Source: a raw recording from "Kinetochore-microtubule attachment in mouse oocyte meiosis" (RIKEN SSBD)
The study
The authors ask how the stability of attachments between kinetochores and spindle microtubules is controlled in space and time during meiosis I in mouse oocytes, including the part played by Aurora B and C kinases.

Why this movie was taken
It is one recording of a set made to follow Aurora B/C activity at chromosomes in live oocytes. The oocyte expresses a FRET sensor of that activity tagged with histone H2B, which places it on chromatin. The archive says 500 nM AZD1152, an Aurora kinase inhibitor, was added 1.5 h after nuclear envelope breakdown; the frame of addition is not recorded, and this oocyte may be an untreated control. Left: confocal fluorescence, maximum projection of 5 planes 5 µm apart; green is the donor channel, magenta the acceptor, scaled separately, so hue is not a calibrated ratio. Right: transmitted light, middle plane. 47 frames about 5.03 min apart, 0 to 231.3 min; stage at the first frame not recorded. Field 30 µm, 0.119 µm per pixel. Smoothed, gamma 0.8, fixed contrast, bleaching uncorrected. Whole-field jumps are probably microscope re-centring.

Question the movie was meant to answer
Does the Aurora B/C sensor signal on the chromosomes change over the recording, and does it differ with the inhibitor?

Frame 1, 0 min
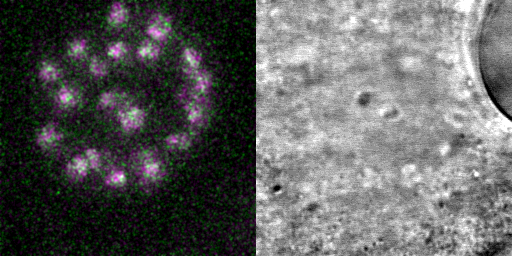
This mouse oocyte is in meiosis I, when 20 bivalents, each a pair of homologous chromosomes held together by crossovers, must attach to a spindle built without centrioles. Each homolog's kinetochores should bind microtubules from one pole, so that tension pulls the pair toward opposite poles. Aurora B and C phosphorylate kinetochore proteins that grip microtubules, loosening attachments so that wrong ones can be replaced, though correct ones may be destabilised too. The H2B-tagged sensor reports the balance between these kinases and opposing phosphatases at chromatin; in sensors of this design, phosphorylation typically lowers FRET, raising donor relative to acceptor. AZD1152, if added here, should shift that balance.

The chromosomes are now condensed and separate, and have not congressed to a plate. Most lie in a ring roughly 20 µm across, with a couple inside it. The smooth cytoplasm around them shows no nuclear outline or nucleolus, so the envelope has probably broken down. This fits early prometaphase, with bivalents around a young, still rounded spindle, although the spindle is unlabelled and projection flattens the arrangement. Donor and acceptor both mark every chromosome, but their grainy mixture gives only a starting point, not a measure of kinase activity.

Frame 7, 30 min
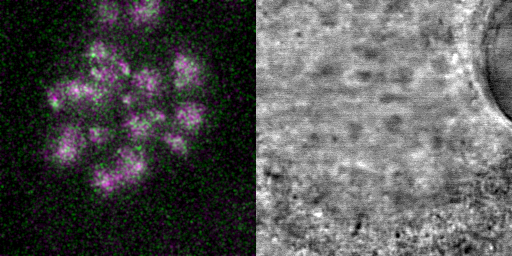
The oocyte is still in prometaphase, and its bivalents are rearranging individually rather than settling into a plate. The ring loosens by about 10 min. Over the next 15 min, chromosomes occupy its formerly open centre, while others stay peripheral, including a pair that remains well apart from the rest. By 30 min they form an irregular, patchy cluster with no common axis.

Neighbours change their spacing and grouping, so drift of the whole cell cannot explain this. Microtubules and chromosome-bound motors are probably moving bivalents over and through the young spindle, often before stable end-on attachment. In other mouse oocytes, chromosomes move over the surface of a still spherical spindle to the rim of its future equator, forming a belt, and the spindle elongates and stretches the bivalents afterward [PMC12457643]. However, tilting of a three-dimensional array, or chromosomes entering the widely spaced imaging planes, could also fill the centre in projection.

Donor and acceptor remain mixed on the chromosomes, and their background-corrected ratio stays within a few percent of its starting level, so the sensor reports no change in Aurora B/C activity here.

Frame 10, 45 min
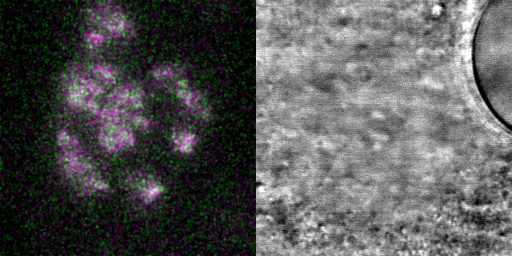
The bivalents are still being moved around the spindle region without congressing. By 35 min the separate clumps give way to a broad, faint patch with a curved file beside it. From 40 to 45 min a central group stands out, with an arc and isolated bivalents around much of its edge. The outlying group also persists; whole-field drift accounts for some of its apparent approach.

Chromosomes both inside and around the edge would fit bivalents spread over a ball-shaped or only weakly bipolar spindle, seen flattened. Frame-to-frame rearrangement is about as strong as in the first half hour, right up to 45 min, so bivalents are probably not yet held by stable attachments. Changes of focus could produce the fainter patch and some of the apparent motion. Without a plate, there is no evidence yet of collective biorientation.

The donor-to-acceptor ratio on the chromosomes stays at its starting level, so the sensor shows no change in Aurora B/C activity.

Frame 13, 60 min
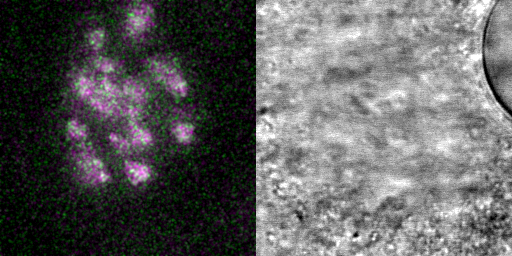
The bivalents are now beginning to settle into a layout that persists, moving mostly locally, though no plate has formed. The clearest change comes by 50 min: the two parts of the outlying group move from about 3 µm to 6 µm apart, then stay separate. The file along one flank also breaks into a small body and a larger clump. Meanwhile the central group, the opposite arc and the isolated bivalents keep their relative order. The set as a whole narrows, from about 18 to 15 µm across, while staying 22-23 µm long.

This fits chromosomes held by more microtubule contacts but still pulled individually, probably through lateral or changing kinetochore attachments. Bivalents parting from neighbours is a likelier reading than homologs separating, because nothing else divides in step. Narrowing along one direction could be the first sign that the set is gathering toward an equator, although rotation of a three-dimensional array could look the same.

Donor relative to acceptor is unchanged on the chromosomes, so the sensor gives no sign that Aurora B/C is being inhibited.

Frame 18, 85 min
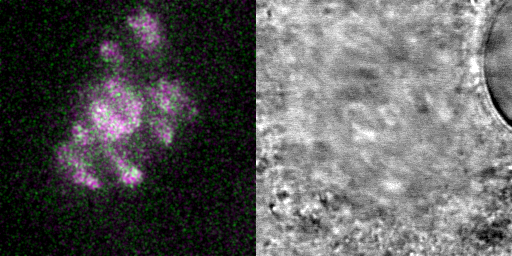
The oocyte is gathering its chromosome set into an elongated band with a compact centre, though many bivalents remain outside the centre, so congression is partial. At 65 min the central bivalents are still discrete clumps spread over about 10 µm. They merge into a broad patch by 70-75 min, then draw into a rounded mass about 7 µm across by 80-85 min. The flanking and outlying bivalents stay around it. The whole array keeps a length of 21-22 µm but narrows from about 15 to 12 µm.

Because the set narrows in one direction only, the spindle is probably moving chromosomes selectively, through motors and kinetochore microtubules, rather than contracting as a whole. Faint streaks in the granule-poor cytoplasm run at about 70-80° to the array's long axis. If they are spindle fibres, the bivalents are gathering into a belt across a spindle that already has an axis. Overlap of chromosomes at different depths could still produce some of the central mass, and without visible kinetochore pairs biorientation cannot be inferred.

Lingering outliers would fit slow error correction, but also normal prometaphase. The donor-to-acceptor ratio over the set stays at its earlier level, so Aurora B/C activity shows no change as the chromosomes gather.

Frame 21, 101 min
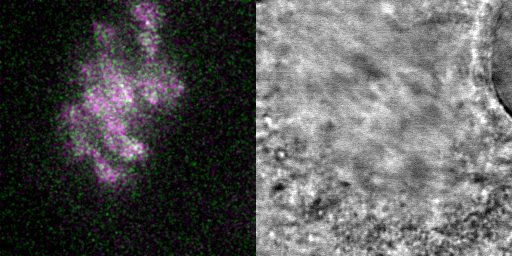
The oocyte keeps its bivalents in a band about 12 µm wide, but within it they loosen and regroup along its length, so this is still unresolved prometaphase. One flanking group reaches the central mass at 91 min, then lies apart from it again at 96 min, partly strung toward the outlying chromosomes. By then the mass has spread to nearly 10 µm along its longer dimension. At 101 min it is irregular and reaches one of the two clumps at the far end, which have themselves come closer together. The array remains about 22 µm long.

The rounding of the central mass seen at 85 min was therefore transient, or partly overlap in projection, whereas the narrowing across the array has held. Bivalents that approach and part again within a belt would fit attachments that do not yet fix them near a midzone. Oblique streaks in the granule-poor cytoplasm, plainer at 101 min, again lie steeply across the array's long axis, at roughly 70-85°. They are probably spindle fibres, with the band lying across them, although nothing labels microtubules or poles.

Donor relative to acceptor is unchanged, so the sensor reports no shift in Aurora B/C activity.

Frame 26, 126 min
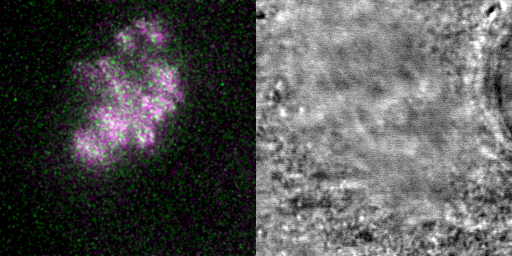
The oocyte is drawing its outlying bivalents in toward the main group, shortening a band that probably already lies across the spindle. Until 116 min the array stays about 22 µm long. By 121-126 min it is near 18-19 µm, mostly because two bodies at one end move in and join as one clump, which nearly meets the main group by 126 min. The outlying pair at the other end also comes closer but stays separate.

Between 106 and 116 min, a few peripheral bivalents look like short rods, roughly parallel and lying across the array's long direction. The cytoplasmic streaks have a similar slant, strengthening the reading of both: kinetochores pulling bivalents along a spindle axis while the set gathers into a belt across it. Still, the rods do not persist, and rotation or tilt could shorten the array in projection, so biorientation remains unproven.

The donor-to-acceptor ratio stays level as the chromosomes draw in, so the sensor shows no change in Aurora B/C activity.

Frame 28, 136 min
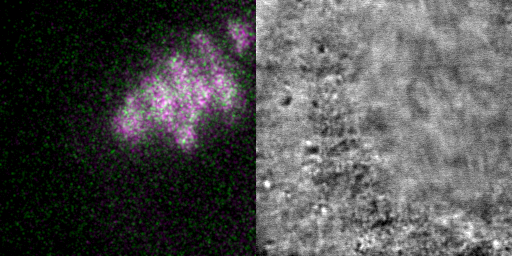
The oocyte keeps its bivalents in one irregular group and turns that group as a whole, rather than gathering it further along its length. The turn has begun by 131 min, when the two outlying bodies also part from about 3.5 to 5 µm. By 136 min the end clump, flanks and outliers have all swung the same way, by roughly 20-25° since 126 min. The array's ends stay about 20 µm apart, so the inward pull noted at 126 min has stalled.

A shared turn suggests chromosomes linked through a common spindle, and the streaks in the granule-poor cytoplasm turn the same way, from about 125° to 107°, as spindle fibres carried with the belt would. The surrounding granules also shift markedly, partly through a jump of the field, so the whole oocyte may have rolled. One outlier now seems joined to the main group by a strand. It could be moving toward the midzone, or simply overlapping in projection after a tilt; the other remains detached.

Donor and acceptor dip together by about 5% at 136 min and their ratio is unchanged, so this is no evidence of bleaching or of altered Aurora B/C activity.

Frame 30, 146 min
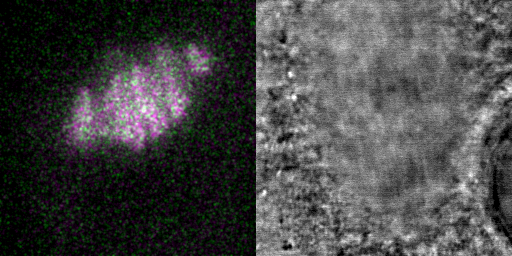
The oocyte is drawing its bivalents into a fuller central mass again, while the array's two ends stay apart. A knob on one flank still projects from the main group at 141 min and is absorbed into its edge by 146 min. The strand joining one outlier likewise merges into a faint shoulder, and the remaining outlier comes from about 10 to 8 µm from the group's centre. At the opposite end, however, a short body becomes more distinct, so the set still spans 19-20 µm. That mixture suggests attachments that hold some bivalents near the middle but not all, although overlap or rolling could produce part of the filling.

The granule-poor cytoplasm, probably the spindle region, is now bordered by granules on both sides, about 20 µm apart at the level of the chromosomes. The band is about 7-8 µm thick at half its brightness and lies across this region, with the faint streaks crossing it at roughly 50-60°. That is the arrangement expected of a belt on a spindle, but no poles or paired kinetochores confirm biorientation.

Donor relative to acceptor stays at the same level, so Aurora B/C activity appears unchanged.

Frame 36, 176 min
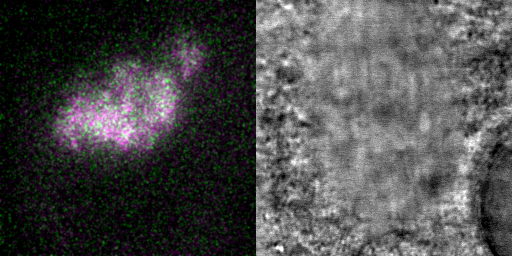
The oocyte is probably holding most bivalents in a loose belt, but some still leave it and return, so attachments are not yet uniformly settled. Between 151 and 166 min the central mass flattens into an oblique band about 18 µm long and 7-8 µm wide. One body about 2.5 µm across protrudes from its flank at 161 min and is detached at 166 min, roughly 6 µm from the band's midline. By 171 min it appears back in contact, and by 176 min that flank is smooth.

An excursion across the band would fit a bivalent pulled poleward, then recaptured or moved back toward the midzone after its microtubule grip changed. Tilt or overlap could mimic this, since the outlying body at one end also merges at 166 min and separates again at 171 min. That reversal means the belt remains provisional; no homologs visibly segregate.

Donor relative to acceptor holds level over the set as a whole. It runs a few percent lower on one side of the band through most of this interval, a little more at 176 min. A bias so small and steady is as likely to be optical as a local difference in Aurora B/C activity.

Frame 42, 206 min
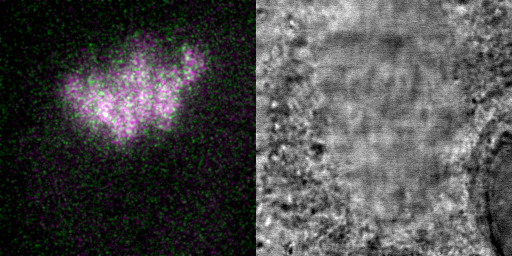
The oocyte still holds most of its bivalents in a belt that keeps its earlier thickness without tightening further. The band stays about 7-8 µm thick at half its brightness, while its outline changes every few minutes, ending with a lobed margin on one flank. The outlying body at one end has moved closer. It is clear of the group at 186 min and joined to it by a shoulder at 196 min, and it stays in contact afterward, which would fit slow congression, though overlap could look the same.

At 201 min a thin rod, about 1 by 3 µm, projects from one flank, roughly parallel to faint streaks in the probable spindle region. By 206 min only a blunt lobe is left there. This is probably a bivalent briefly pulled or stretched toward one pole, then drawn back, much like the earlier excursion. Attachments therefore still seem to be changing, and homologs are not segregating as a set.

Donor relative to acceptor remains level over the whole set. The slight bias between the belt's two sides continues at a few percent or less, with no new local change in Aurora B/C activity.

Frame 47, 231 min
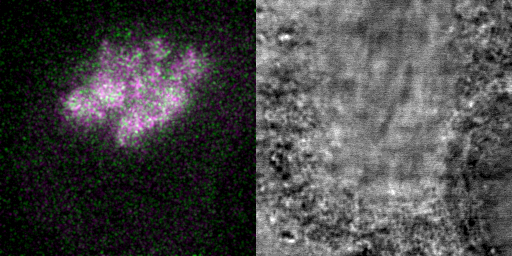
The oocyte ends the recording with its bivalents still in a loose belt that first tightens and then widens. By 211-216 min they draw into the smoothest oblique band yet, about 18-20 µm long and 9-10 µm deep in outline, with the outlying body attached by a neck. That gathering does not last. From 221 min, knobs appear along one margin and a thin rod juts briefly from the other. By 231 min the group is about 12 µm deep, with separate lobes on one side and a notch in the other.

Projections on both sides suggest bivalents being pulled poleward individually. Steep streaks in the granule-poor cytoplasm, clearest at 226-231 min, probably mark spindle fibres. They cross the belt at roughly 55-60° rather than squarely, so its geometry remains uncertain. The widening could be the start of homolog separation, but without two opposed sets, tilt or renewed loosening is likelier.

The background-corrected donor-to-acceptor ratio is the same here as at 0 min, within a few percent, and total chromosome signal has not faded. The sensor therefore gives no sign that Aurora B/C activity fell in this oocyte, as an effective dose of AZD1152 given during the recording should have caused.

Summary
In mouse meiosis I, motors and microtubules move bivalents over a spindle built without centrioles. Aurora B/C can loosen kinetochore attachments so that faulty ones are replaced, while phosphatases oppose the kinases.

At 0 min this oocyte had separate, condensed bivalents, mostly in a ring about 20 µm across, consistent with early prometaphase. The ring filled and became a patchy cluster by 30 min; rearrangement stayed strong until about 45 min and then eased. From about 60 to 90 min the set narrowed from 15 to 12 µm while staying about 22 µm long. It lay across faint cytoplasmic streaks that are probably spindle fibres, so a belt was probably forming around a spindle with an axis. Outlying bivalents drew in from 121 min, the array and streaks turned together, and from about 141 min most chromosomes formed a band 7-8 µm thick. Individual bodies still left and rejoined it. The belt was smoothest at 211-216 min, then widened to about 12 µm in outline by 231 min. I saw no clear homolog segregation. Attachments probably stayed unsettled, although tilt and projection limit that reading.

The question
In this oocyte the sensor signal does not change. The background-corrected donor-to-acceptor ratio on the chromosomes stays level from 0 to 231 min, varying by about 2% between frames with no sustained trend, and total chromosome signal does not fade. The same measurement finds clear changes in two other oocytes of the set. The ratio falls by about half in L12 and by 40-45% in L10, mostly within the first 35 min, the direction expected when this type of sensor loses phosphorylation [PMC4798973]. A fourth, L22, stays level until a small late rise. Because each movie is scaled separately, I used image noise to put them on one scale. This oocyte then sits near the starting level of L12 and L10, about twice their final level, while L22 sits at the low level throughout. So this is probably an untreated oocyte with sustained Aurora B/C activity, L12 and L10 were probably inhibited near the start, and L22 before its first frame.

Behaviour agrees: L12 and L22 pull their chromosomes into a dumbbell-shaped mass without a stable belt late in the recording, L10 ends with a stretched, tangled mass, and this oocyte does none of that. Elsewhere, AZD1152 and related inhibitors cause misaligned chromosomes and failed cytokinesis in oocytes [PMC3937256]. Treatment labels are not given, the noise scaling assumes equal detector settings, and a whole-set ratio could miss changes confined to kinetochores.

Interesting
1. Single bodies leave the belt and return (161-176 and 201-206 min) while the whole-set sensor ratio stays level. These could be bivalents losing and regaining balanced attachment under continuing error correction. Confidence is moderate for the movement and low for the cause. Track labelled kinetochores and microtubules in three dimensions, then test attachment with cold treatment.

2. The set narrows along one direction from about 60 min, roughly across the streaks, before any plate appears; the rounded central mass at 85 min is only a passing feature, and the late belt widens again (216-231 min). Belt formation may precede stable biorientation, or the spindle may tilt. Confidence is moderate for the narrowing and low that late alignment is lost. Finer z-sections with labelled poles would decide; longer imaging would test whether the late widening precedes anaphase.

3. Between 126 and 146 min, the chromosome array turns by roughly 30°, and the streaks by about 35°, as the large smooth body beside it, possibly an injected oil droplet, shifts the same way around it. This favours the whole oocyte rolling over the spindle turning within it. Confidence is moderate. Track cortical and cytoplasmic landmarks alongside labelled spindle poles.

